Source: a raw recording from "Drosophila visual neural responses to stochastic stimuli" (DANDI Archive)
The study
The authors alter ion channel expression in single cell types of the fly motion-detection circuit to ask how input timing sets the speed tuning of direction-selective T4 (light edges) and T5 (dark edges) cells. Mi1 is an excitatory input to T4.

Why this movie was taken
It is one of many recordings, covering several genotypes and controls, not chosen for what it shows; it may be uneventful. A living female fly overexpresses the potassium channel slowpoke in Mi1 (T4T5_GC6f_Mi1_Slo). Two-photon imaging (930 nm) of the optic lobe; T4 and T5 express GCaMP6f, brighter when calcium rises. Left: fluorescence, fixed contrast. Right: dF/F against each pixel's 25th percentile in this clip, black -39.1%, white +283.6%, so no change is dark grey; dim pixels damped. The session used visual stimuli, but what was shown, and when, is not stored. Horizontal stripes or uniform flicker are probably stray stimulus light. Excerpt: raw frames 1-780 of 12762, 4 averaged per frame, about 0.31 s apart, 0-59.69 s, assuming 13 Hz (series header says 3 Hz). Apparently already motion-corrected; black margins and jumps can remain, and 5 raw frames were moved back. 1 px smoothing; bleaching uncorrected. Scale not recorded; view may be rotated or mirrored. No structures are labelled.

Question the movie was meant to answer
Does calcium fluorescence in the T4/T5 population change during the session, and if so where and when?

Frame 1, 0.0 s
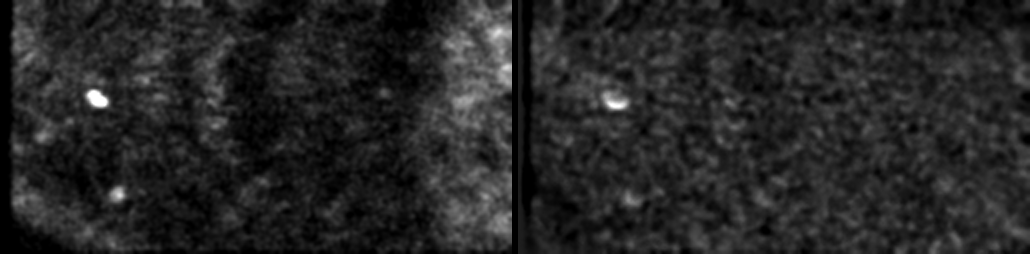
T4 and T5 neurons compute the direction of visual motion, and here both carry GCaMP6f, so fluorescence follows their calcium. From other work, T4 dendrites lie in the inner medulla and T5 dendrites in the outer lobula, and both send axons into four lobula plate layers, each tuned to one cardinal direction (PMC5997761). A T4 cell compares excitation and inhibition arriving with different delays from neighbouring points in space; Mi1 supplies part of its cholinergic excitation for light increments (PMC8891015). Slowpoke is a calcium-activated potassium channel, so extra copies in Mi1 should alter how its depolarization is shaped and ended, and might shift T4 speed tuning. T5 lacks direct Mi1 drive but shares the indicator, so this signal alone cannot separate the two.

At the outset the population looks close to its resting level. The field is probably lobula plate. The patchy zone holds two parallel bands of arbor, an outer one and one bordering the dim gap, and the gap holds two fainter bands, as expected of four layers. The brightest tissue, beyond the gap, contains ring-like profiles suggesting cytoplasm around nuclei, so it is probably the cell-body zone; T4/T5 somata intermingle in the lobula plate cortex (PMC4496578). Two compact spots stand out, perhaps swollen neurites. The brighter one's crescent-shaped dF/F could reflect slight displacement rather than calcium entry.

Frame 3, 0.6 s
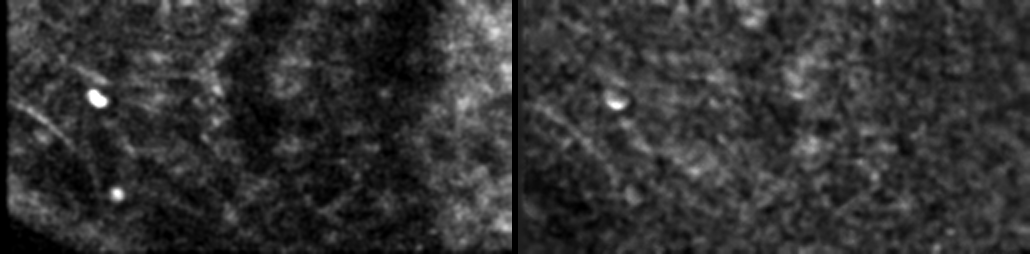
The T4/T5 arbors probably show a broad but weak calcium rise as the recording begins, mixed with a small tissue shift. Mean dF/F in all four arbor bands roughly triples from 0.0 to 0.6 s, to about 35-50%, while the probable cell-body zone changes much less. A rise shared by every layer is not what one moving edge would give; a sudden change in overall light, as the screen or laser comes on, could do it. A few column-sized patches in the dim gap stand out within this rise.

Movement also contributes. A thin, arcing neurite comes into view beside the compact spots at 0.3 s and is traceable for longer by 0.6 s, and a short fibre sharpens next to the brighter spot. T4 and T5 do not grow processes this fast. Several fibres sharpening while the field edge moves fits displacement better than filling of existing axons, and the brighter spot's one-sided dF/F also suggests an offset. Sharper focus alone could therefore explain some of the broad rise.

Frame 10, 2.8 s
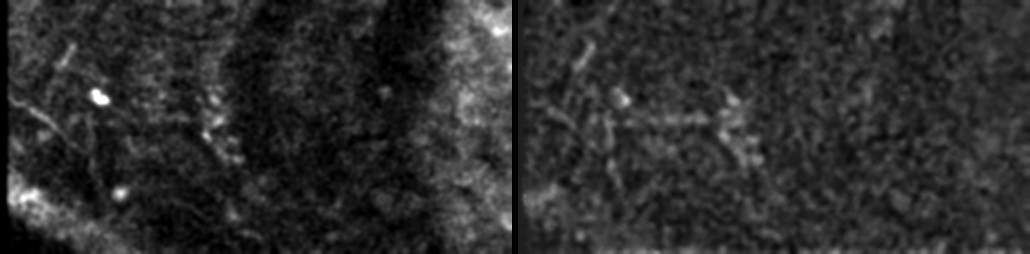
A small group of T4/T5 arbors, or perhaps a single cell, may have gained calcium at the end of this interval. At 2.8 s a cluster of bead-like varicosities bordering the dim gap rises in dF/F together with a thin, straight process running to it from the side of the compact spots, while neighbouring arbors stay near baseline. A fibre and its varicosities rising together within about 0.3 s suits calcium entering one branched neuron, and GCaMP6f is fast enough to show it.

Focus shift remains a serious rival. At the same moment a separate vertical fibre and the neuropil at the tissue margin also brighten, and a short oblique fibre seen at 2.2 s returns after nearly vanishing at 2.5 s. The arcing neurite likewise strengthens and fades repeatedly as the field edge moves.

The broad rise across the four bands fades gradually over about 2 s, so it was transient, and the probable cell-body zone shows no response of its own.

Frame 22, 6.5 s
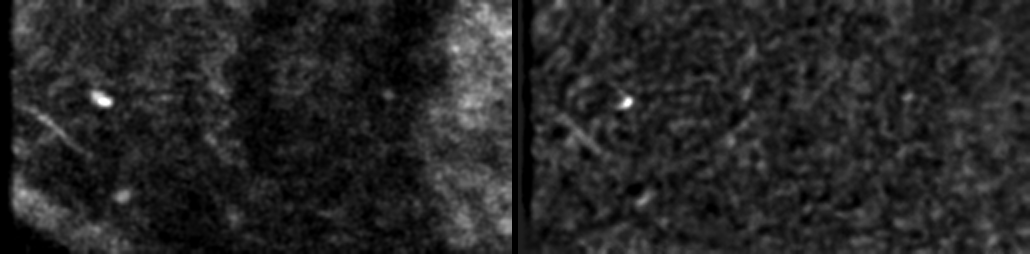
The T4/T5 population shows no shared calcium rise now, and the changes in single neurites look more like tissue motion. The straight process and varicosities that rose together at 2.8 s are down by 3.4 s, when the arcing neurite strengthens instead and a column-sized patch in the dim gap brightens briefly. By 4.0 s a different varicosity with a short curved process stands out further along the same border, and it is still visible at 5.2 s. The earlier process and varicosities partly return at 4.6 s. GCaMP6f could decay this quickly, so brief calcium events in single cells remain possible, but different fibres taking turns suits a focal plane that rocks in depth.

At 6.5 s the brighter compact spot has an intense dF/F edge, yet its fluorescence has not clearly grown. The arcing neurite and second spot are offset the same way and the blank margin widens, so this is sideways displacement, not calcium entry.

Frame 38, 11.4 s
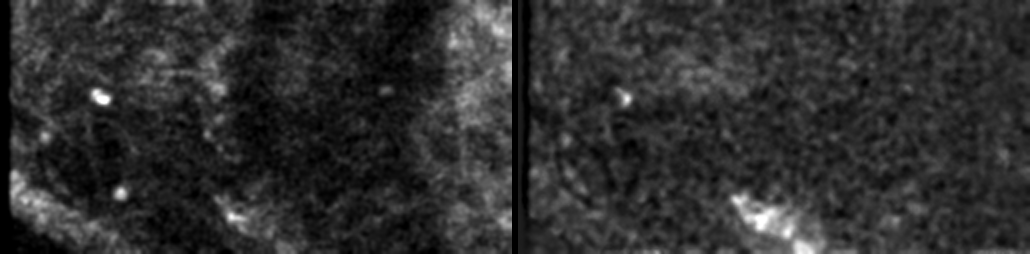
A local group of T4/T5 arbors has probably taken up calcium together, the first strong response here. It begins at 10.8 s as a spot at the field edge and by 11.4 s fills an oblique wedge of arbor at the margin end of the patchy zone, with the highest dF/F so far and plainly brighter raw fluorescence. A weaker, diffuse rise appears in the same zone level with the brighter compact spot, while the probable cell-body zone stays near baseline.

T4/T5 arbors are retinotopic, so an edge entering a small part of visual space would drive neighbouring columns like this. Other flies in the study, including a control without the Mi1 manipulation, also become active at 11-12 s, so a shared stimulus is likelier than spontaneous firing. The signal cannot say whether T4 or T5 responded, or what Mi1's extra slowpoke did.

Earlier, a few border varicosities rise briefly at 7.7 and 9.2 s, too little to separate calcium from focus, and the arcing neurite fades after 8.9 s. The tissue shifts sideways slightly at 10.8-11.4 s, but far less than the wedge's width, and a filled patch is not a displaced edge, so calcium is likelier than motion.

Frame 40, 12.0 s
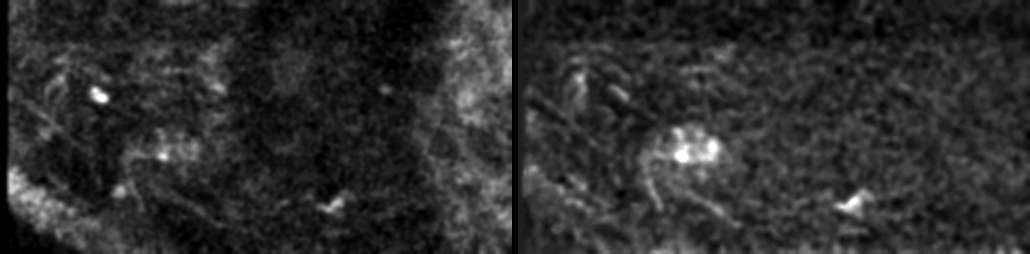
Calcium activity now sweeps inward along the T4/T5 arbors, from the margin end of the patchy zone toward the brighter compact spot. The oblique wedge is fading by 11.7 s, as a row of varicosities further in begins to rise. By 12.0 s a compact cluster further in again is strongly raised in dF/F and brighter in raw fluorescence. The centre of activity has moved steadily since 11.1 s, mostly along the outer band. An edge crossing neighbouring retinotopic columns predicts just this order, and unrelated firing in different cells does not. The wedge's inner part keeps about 60% of its dF/F at 11.7 s and 20% at 12.0 s, a graded decline that suits GCaMP6f, so calcium clearance can explain it without a focus change.

Other details are less secure. At 12.0 s a curved fibre meeting the cluster, an oblique fibre, several neurites near the brighter spot and a kinked process in the dim gap all appear together. Part of this may be refocusing, and calcium filling the axons that feed the active arbors is another possibility. The probable cell-body zone shows no shared rise.

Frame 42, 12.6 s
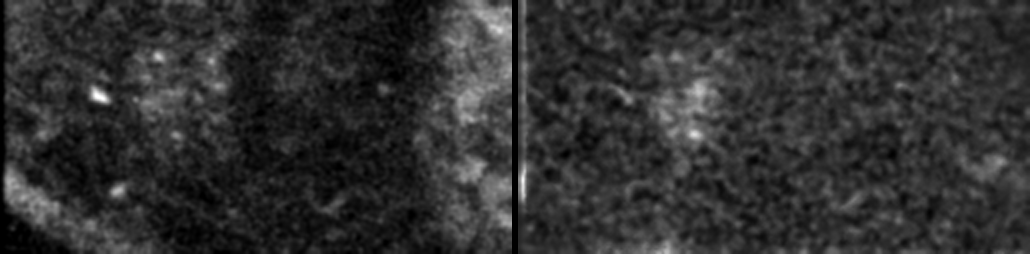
The inward sweep of calcium continues through the T4/T5 arbors of the patchy zone. At 12.3 s the active patch extends from the compact cluster into an oblique row of varicosities reaching toward the brighter spot, bright in both raw fluorescence and dF/F, and covers the largest area so far. By 12.6 s a diffuse rise lies further in again, with one persistent varicosity, while the arbors nearest the margin are back near baseline. The centre of activity keeps moving away from the margin at about the same pace, which strengthens the idea of an edge crossing columns one after another. Both compact spots move by little more than a pixel, so calcium rather than displacement carries the sweep.

Focus still contributes: the curved fibre is largely lost by 12.3 s, the oblique fibre fades by 12.6 s, and the blank margin appears and refills as the image jumps. The kinked process in the dim gap declines gradually from 12.0 s, which suits calcium decay as well as refocusing.

The probable cell-body zone gains a small, modest patch at 12.3 s that persists at 12.6 s, perhaps a newly focused cell, but shows no shared rise.

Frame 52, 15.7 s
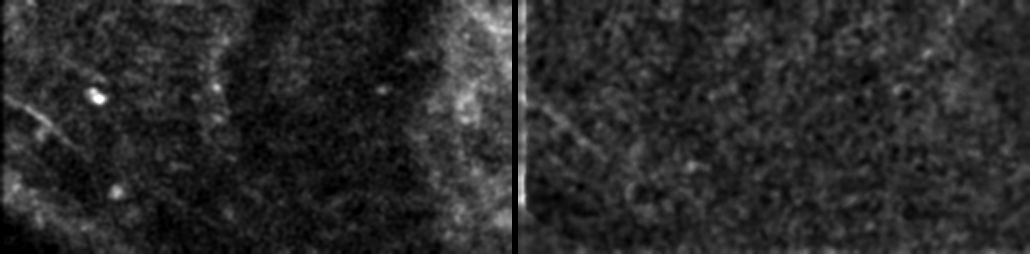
The sweep reaches the far end of the T4/T5 arbors and then subsides. At 12.9 s a row of varicosities in the outer band, beyond the level of the brighter compact spot, is raised while the arbors behind it are quiet. From 13.2 s the activity lies in the border band at the end of the field furthest from the margin, where a few bead-like varicosities are strongest at 13.8 s in both dF/F and raw fluorescence, then halve by 14.2 s. This is the opposite end of the patchy zone from the 11.4 s wedge, so about two and a half seconds took the activity across the whole field. The late border group could be the end of the same sweep or a separate response in a differently tuned layer.

Movement still contributes: streaked neuropil and a kinked neurite near the brighter spot at 13.2 s suggest a jolt. Two or three neighbouring varicosities rise weakly at 15.1 s and are near baseline at 15.7 s, too brief to separate calcium from focus. A long neurite between the compact spots then reappears, probably through refocusing. The probable cell-body zone rises by no more than about 28%, as its ring-like profile sharpens, which suits refocusing.

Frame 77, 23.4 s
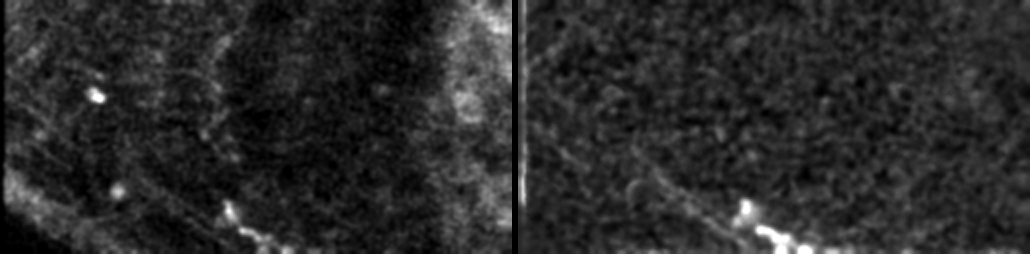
A beaded T4/T5 process near the tissue margin takes up a large amount of calcium, in the most intense local signal so far. At 22.2 s this neuropil is near baseline. At 23.1 s activity appears at the field edge, and by 23.4 s a chain of swollen varicosities running out of the field, on the second compact spot's side of the dim gap, nears the top of the dF/F scale and is equally bright in raw fluorescence. The first sweep began at the same place 12.0 s earlier, so a repeated stimulus is the simplest explanation. Other flies recorded in the study are also active at about this time.

Two thin, roughly parallel fibres leading to the chain from beside that spot rise more weakly, as expected if calcium is concentrated in terminals and lower in the neurites supplying them. Refocusing contributes elsewhere: the arcing neurite, strongest at 21.2 s when the arbors are quiet, is largely lost by now.

Earlier, a row near the brighter spot, where the sweep passed at 12.9 s, rises at 16.9 s and declines over about half a second, and neighbouring fibres rise weakly at 19.7 s. The probable cell-body zone shows no comparable rise.

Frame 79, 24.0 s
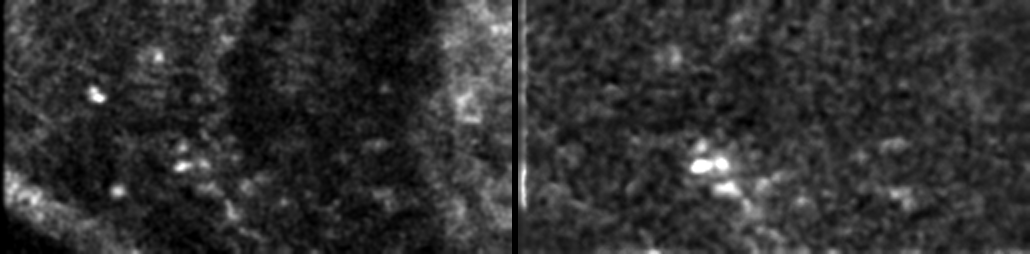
Calcium activity sweeps inward again, passing from the margin-side chain to neighbouring T4/T5 arbors within about 0.6 s. At 23.7 s the chain's outer part is declining while its inner part swells into an intensely bright spindle. By 24.0 s the spindle has halved, and three or four separate varicosities further in, toward the compact spots, are strongly raised in both dF/F and raw fluorescence. Both spots hold position, so displacement cannot explain this. The sweep follows the same outer band, direction and pace as the one at 11.1-12.6 s, as expected if an edge crossed the same retinotopic columns twice.

The chain and the spindle each decline over two or three frames, which suits GCaMP6f decay, and the border band responds far less than the outer one. Direction selectivity would confine a sweep to one layer in this way. The two parallel fibres vanish by 23.7 s while the spindle brightens, weakening my earlier idea that they supply the chain.

A small patch in the dim gap, beside the probable cell-body zone, rises at 23.7 s and persists. At 24.0 s a spot level with the brighter compact spot also rises ahead of the main front, so the order is not perfectly regular.

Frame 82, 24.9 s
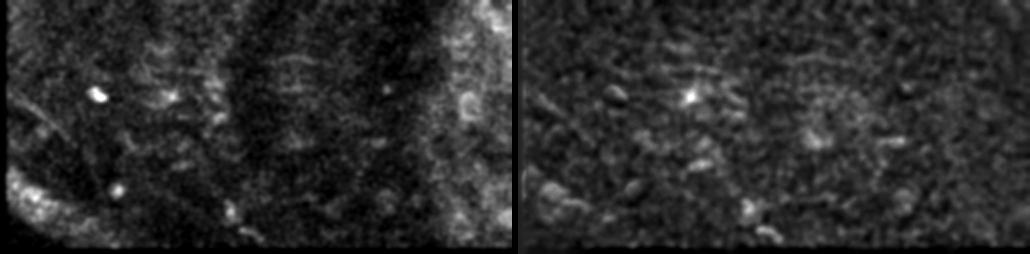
Activity in the T4/T5 arbors continues stepping away from the margin, as calcium rises in successive groups of terminals. The inner varicosities stay strongly raised at 24.3 s, with a weaker halo of neuropil, then subside to a diffuse rise by 24.6 s. By 24.9 s a separate varicosity roughly level with the brighter compact spot is raised instead. Together with the field-edge onset at 23.1 s, this makes a consistent inward progression over about 1.8 s, as expected if an edge crossed neighbouring retinotopic columns.

The dim gap responds in the same order. The patch beside the probable cell-body zone is declining at 24.3 s, when a separate, tapered terminal further in becomes intense; it then falls by about half per frame, while other patches there stay modestly raised through 24.9 s. Two groups in the gap stepping inward alongside the outer band suggests that arbors in another layer share the same visual position. The graded decline favours calcium over refocusing.

The arcing neurite's return and the compact spots' one-sided dF/F at 24.9 s show movement still contributes, so the last varicosity is less certain. The probable cell-body zone remains near baseline.

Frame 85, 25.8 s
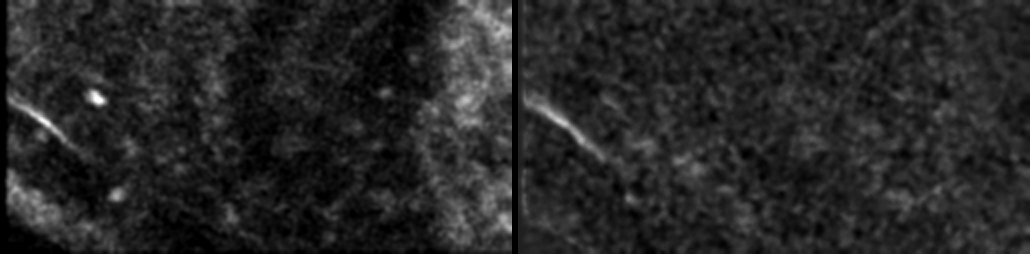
The second inward sweep ends here, and the T4/T5 arbors return toward resting calcium. The varicosity level with the brighter compact spot is gone by 25.2 s, so it was raised in only one frame and is weak support for the last step of the progression. A neighbouring varicosity, nearer the second spot's level, stays raised through 25.5 s and is faint by 25.8 s. A patch in the dim gap fades in a similarly graded way. These declines suit calcium clearance and GCaMP6f decay.

Meanwhile the arcing neurite brightens steadily to become the strongest dF/F signal. Calcium could be filling that axon, but refocusing is likelier: it was equally bright at 21.2 s, when the arbors were quiet, and dim at the height of the sweep. The second spot also dims, and a ring-like profile in the probable cell-body zone blurs away by 25.5 s. That drift may hasten some of the fading too. The cell-body zone still shows no shared rise.

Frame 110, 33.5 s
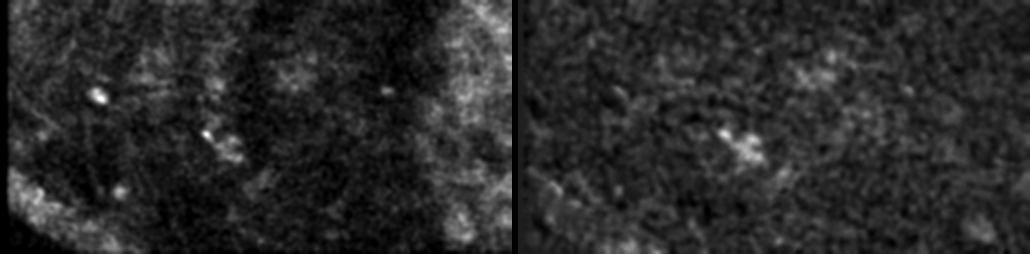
After several quiet seconds, separate groups of T4/T5 arbors have probably taken up calcium at about the same time. From 27.1 to 32.9 s almost all the neuropil sits near baseline, so activity comes in bouts, as intermittent visual drive would produce. A few varicosities flicker weakly at 31.1 s, but the brighter compact spot and arcing neurite rise too, so slight movement is likelier.

By 33.5 s a tight cluster of varicosities in the border band beside the dim gap is strongly raised in both dF/F and raw fluorescence, together with a broader, weaker patch inside the gap. Both compact spots hold position, favouring calcium. The bout starts mid-field and in the border band, unlike the two inward sweeps, which entered at the field edge. A small patch of the probable cell-body zone and the margin beside the second spot also rise modestly. However, faint fibres appear near that spot, so refocusing may contribute.

The arcing neurite fades over about 3 s, slower than GCaMP6f decay after a brief event, which suits gradual focal drift. The cell-body zone shows no rise as a whole.

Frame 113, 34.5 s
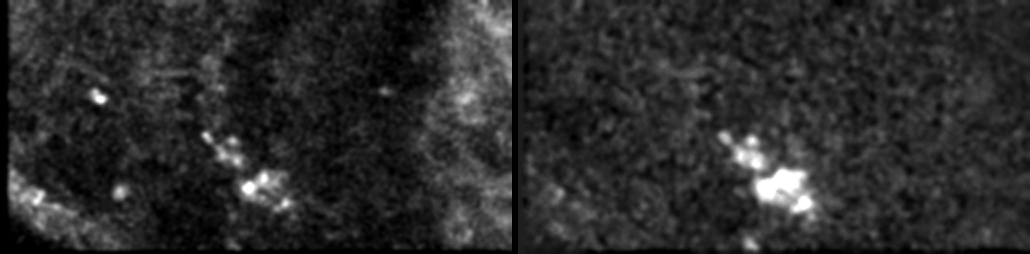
Calcium now sweeps the opposite way through the T4/T5 arbors, along the border of the dim gap toward the margin. At 33.8 s a ring of varicosities near the brighter compact spot and a short chain at the border rise, while the cluster seen at 33.5 s weakens. By 34.2 s that cluster reaches the top of the dF/F scale; by 34.5 s it has fallen but stays raised, as an adjacent group toward the margin becomes equally intense. Both compact spots hold position, and the overlapping, graded decline suits GCaMP6f, so calcium is favoured over displacement.

The layer has changed with the direction. Most of this activity lies in the border band, whereas the inward sweeps ran mainly in the outer band. In other work, the first two lobula plate layers represent front-to-back and back-to-front motion (PMC5997761), so an edge moving in reverse should drive the neighbouring layer. That makes direction-selective responses likelier than spontaneous firing, although the bands have not been labelled.

The cluster's dip at 33.8 s and the ring in the outer band break a simple sweep, and a thin fibre appearing near the margin then suggests brief refocusing. The dim-gap patch fades by 34.2 s.

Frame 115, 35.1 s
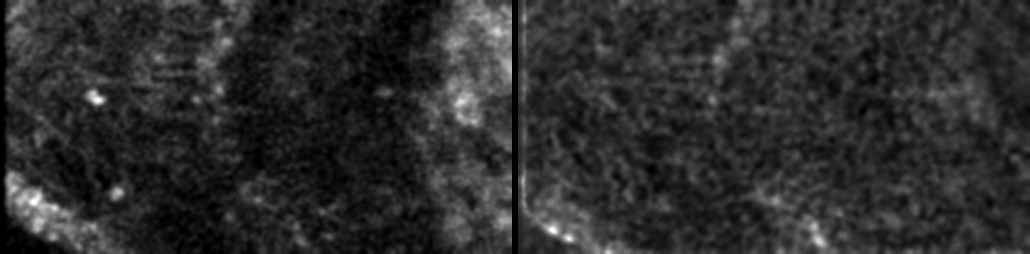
The outward sweep reaches the margin end of the T4/T5 arbors and switches off in the order it switched on. The varicosities nearer the brighter compact spot are back near baseline by 34.8 s, while the group beside them toward the margin stays strongly raised though less extensive, and its active part reaches a little further toward the margin. By 35.1 s only weak remnants of the sweep are left, the clearest at the field edge. Activity thus leaves the field there 12.0 s after the second inward sweep entered at 23.1 s, and 24.0 s after the first entered. Such regular timing, with the direction reversed, suits a programmed stimulus better than spontaneous activity.

The first group loses its dF/F over about 0.6 s, within GCaMP6f's range, so the decline needs no focus change. By 35.1 s the brain has, however, shifted slightly sideways: both compact spots move the same way and the blank margin narrows, so the bright dF/F along the tissue's outer edge is probably displacement. The ring-like profile in the probable cell-body zone sharpens with only a faint, diffuse dF/F rise, which suits refocusing better than a shared response.

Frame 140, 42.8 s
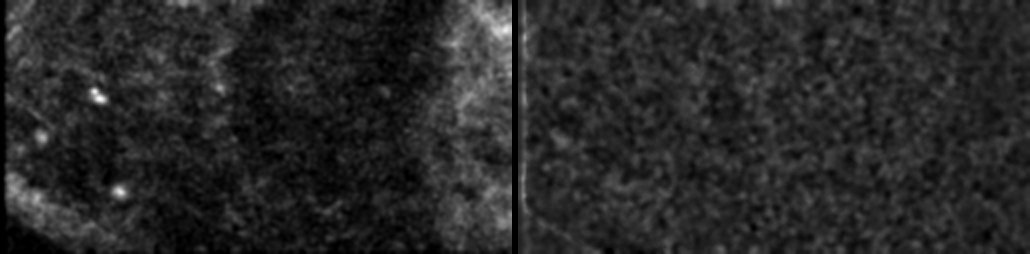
A smaller T4/T5 response follows the outward sweep before the population goes quiet. From 35.4 s varicosities in the border band, at the end of the field furthest from the margin, rise in dF/F and raw fluorescence and stay raised for about a second. At 36.3 s a broader patch inside the dim gap joins them. A slight sideways shift from 35.4 s may add to the border signal, but it cannot make a filled patch in the gap. The same border site rose at 13.2-13.8 s, after the first inward sweep, so it may hold cells that answer a later part of the stimulus. A border group and a gap patch also rose together at 33.5 s, perhaps because arbors in separate layers share a visual position.

By 37.5 s both groups are at baseline, and no comparable response appears through 42.8 s. Long silences between organized bouts suit intermittent stimuli. The ring-like profile blurs by 38.8 s, and a varicosity between the compact spots sharpens at 42.8 s with little dF/F, suggesting focal drift. The probable cell-body zone shows no clear shared response.

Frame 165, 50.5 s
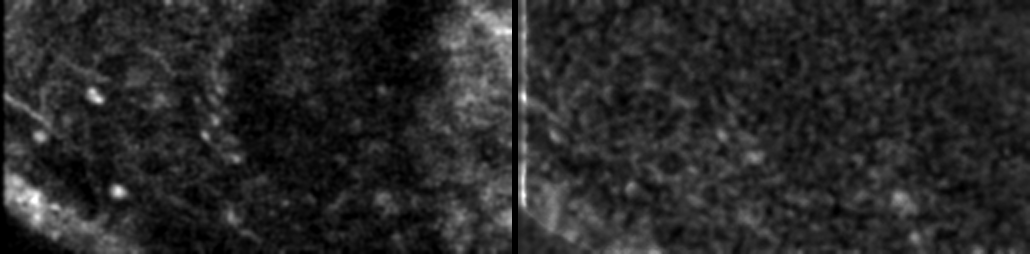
A second outward sweep crosses the T4/T5 arbors, this time in the border band and both bands inside the dim gap together. It starts at 45.5 s in the gap, level with the brighter compact spot. By 45.8 s a strong gap patch is active with a border group and a straight process running to it; at 46.2 s border varicosities nearer the margin take over. By 46.8 s a zigzag of varicosities further along the gap is strongly raised in dF/F and raw fluorescence. Activity reaches the field edge at 47.1 s, 12.0 s after the previous sweep did, at a similar pace. The outer band stays almost silent, as it was through most of the earlier outward sweep, which supports layer-specific direction tuning. Both compact spots hold position, favouring calcium.

A rounded gap patch nearer the probable cell-body zone and the margin rises at 47.1 s, as the sweep arrives, and remains visible through 50.5 s. That is far longer than GCaMP6f decay, suggesting prolonged activity or slow drift.

The arcing neurite brightens from 45.2 s and fades by 46.5 s; refocusing is likely, since it often does so without a sweep. Border varicosities rise weakly around 49.8 s as fine fibres sharpen, so this may be refocusing too.

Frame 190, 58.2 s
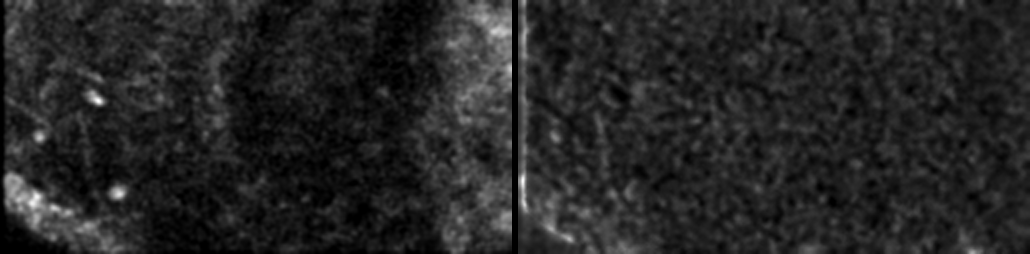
The T4/T5 population mostly returns to rest over this interval, with one possible small calcium event. At 51.7 s a short, branching process near the margin, roughly where the intense chain appeared at 23.4 s, rises in dF/F and raw fluorescence, with a faint neurite running toward it from the second compact spot's side. It was already faintly visible at 50.5 s and is near baseline by 52.9 s. Both compact spots hold position, so a weak response in one neuron is possible, but refocusing fits as well. The dim-gap patch also subsides by 52.9 s, ending its modest activity.

The arcing neurite brightens at 54.2 s and is nearly lost by 58.2 s, while a thin neurite between the compact spots appears instead, which again suits drift in depth. At 56.9 s two streaks aligned across the patchy zone and dim gap probably reflect stray stimulus light or a scan-line jolt, not calcium. The probable cell-body zone shows no shared rise, so the population is quiet between bouts.

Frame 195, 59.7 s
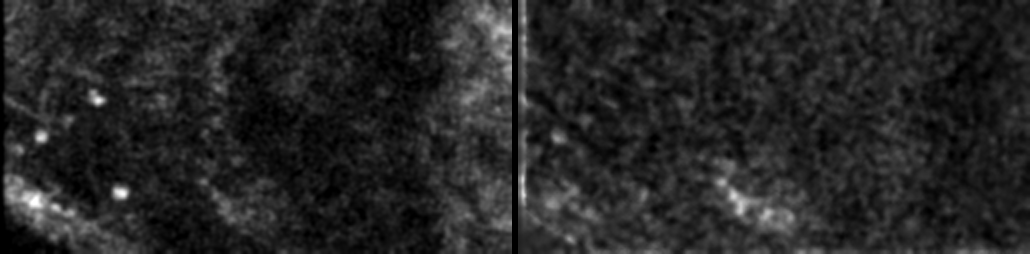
An inward sweep of calcium begins again in the T4/T5 arbors as the clip ends. After rest through 58.8 s, a compact group at the field edge, at the margin end of the dim gap, rises sharply at 59.1 s. By 59.4 s the activity spreads to adjoining varicosities further in. By 59.7 s the outermost part has faded and a branching chain further in is raised, weaker but clear in raw fluorescence too.

The timing and path are those of the earlier inward sweeps. Activity enters at the same place, 48.0 s after the first and 36.0 s after the second, and 12.0 s after the last outward sweep left there, and it follows the outer band more than the border band. Edges crossing the same retinotopic columns every 12 s, in either direction, explain this well. Other flies in the study, including one control, become active at this same moment, so spontaneous activity is now an unlikely cause.

The compact spots move by about a pixel or less, so displacement is unlikely, but the neurite between them fades, so focus still drifts. Responses stay local and brief, and the probable cell-body zone shows no shared rise.

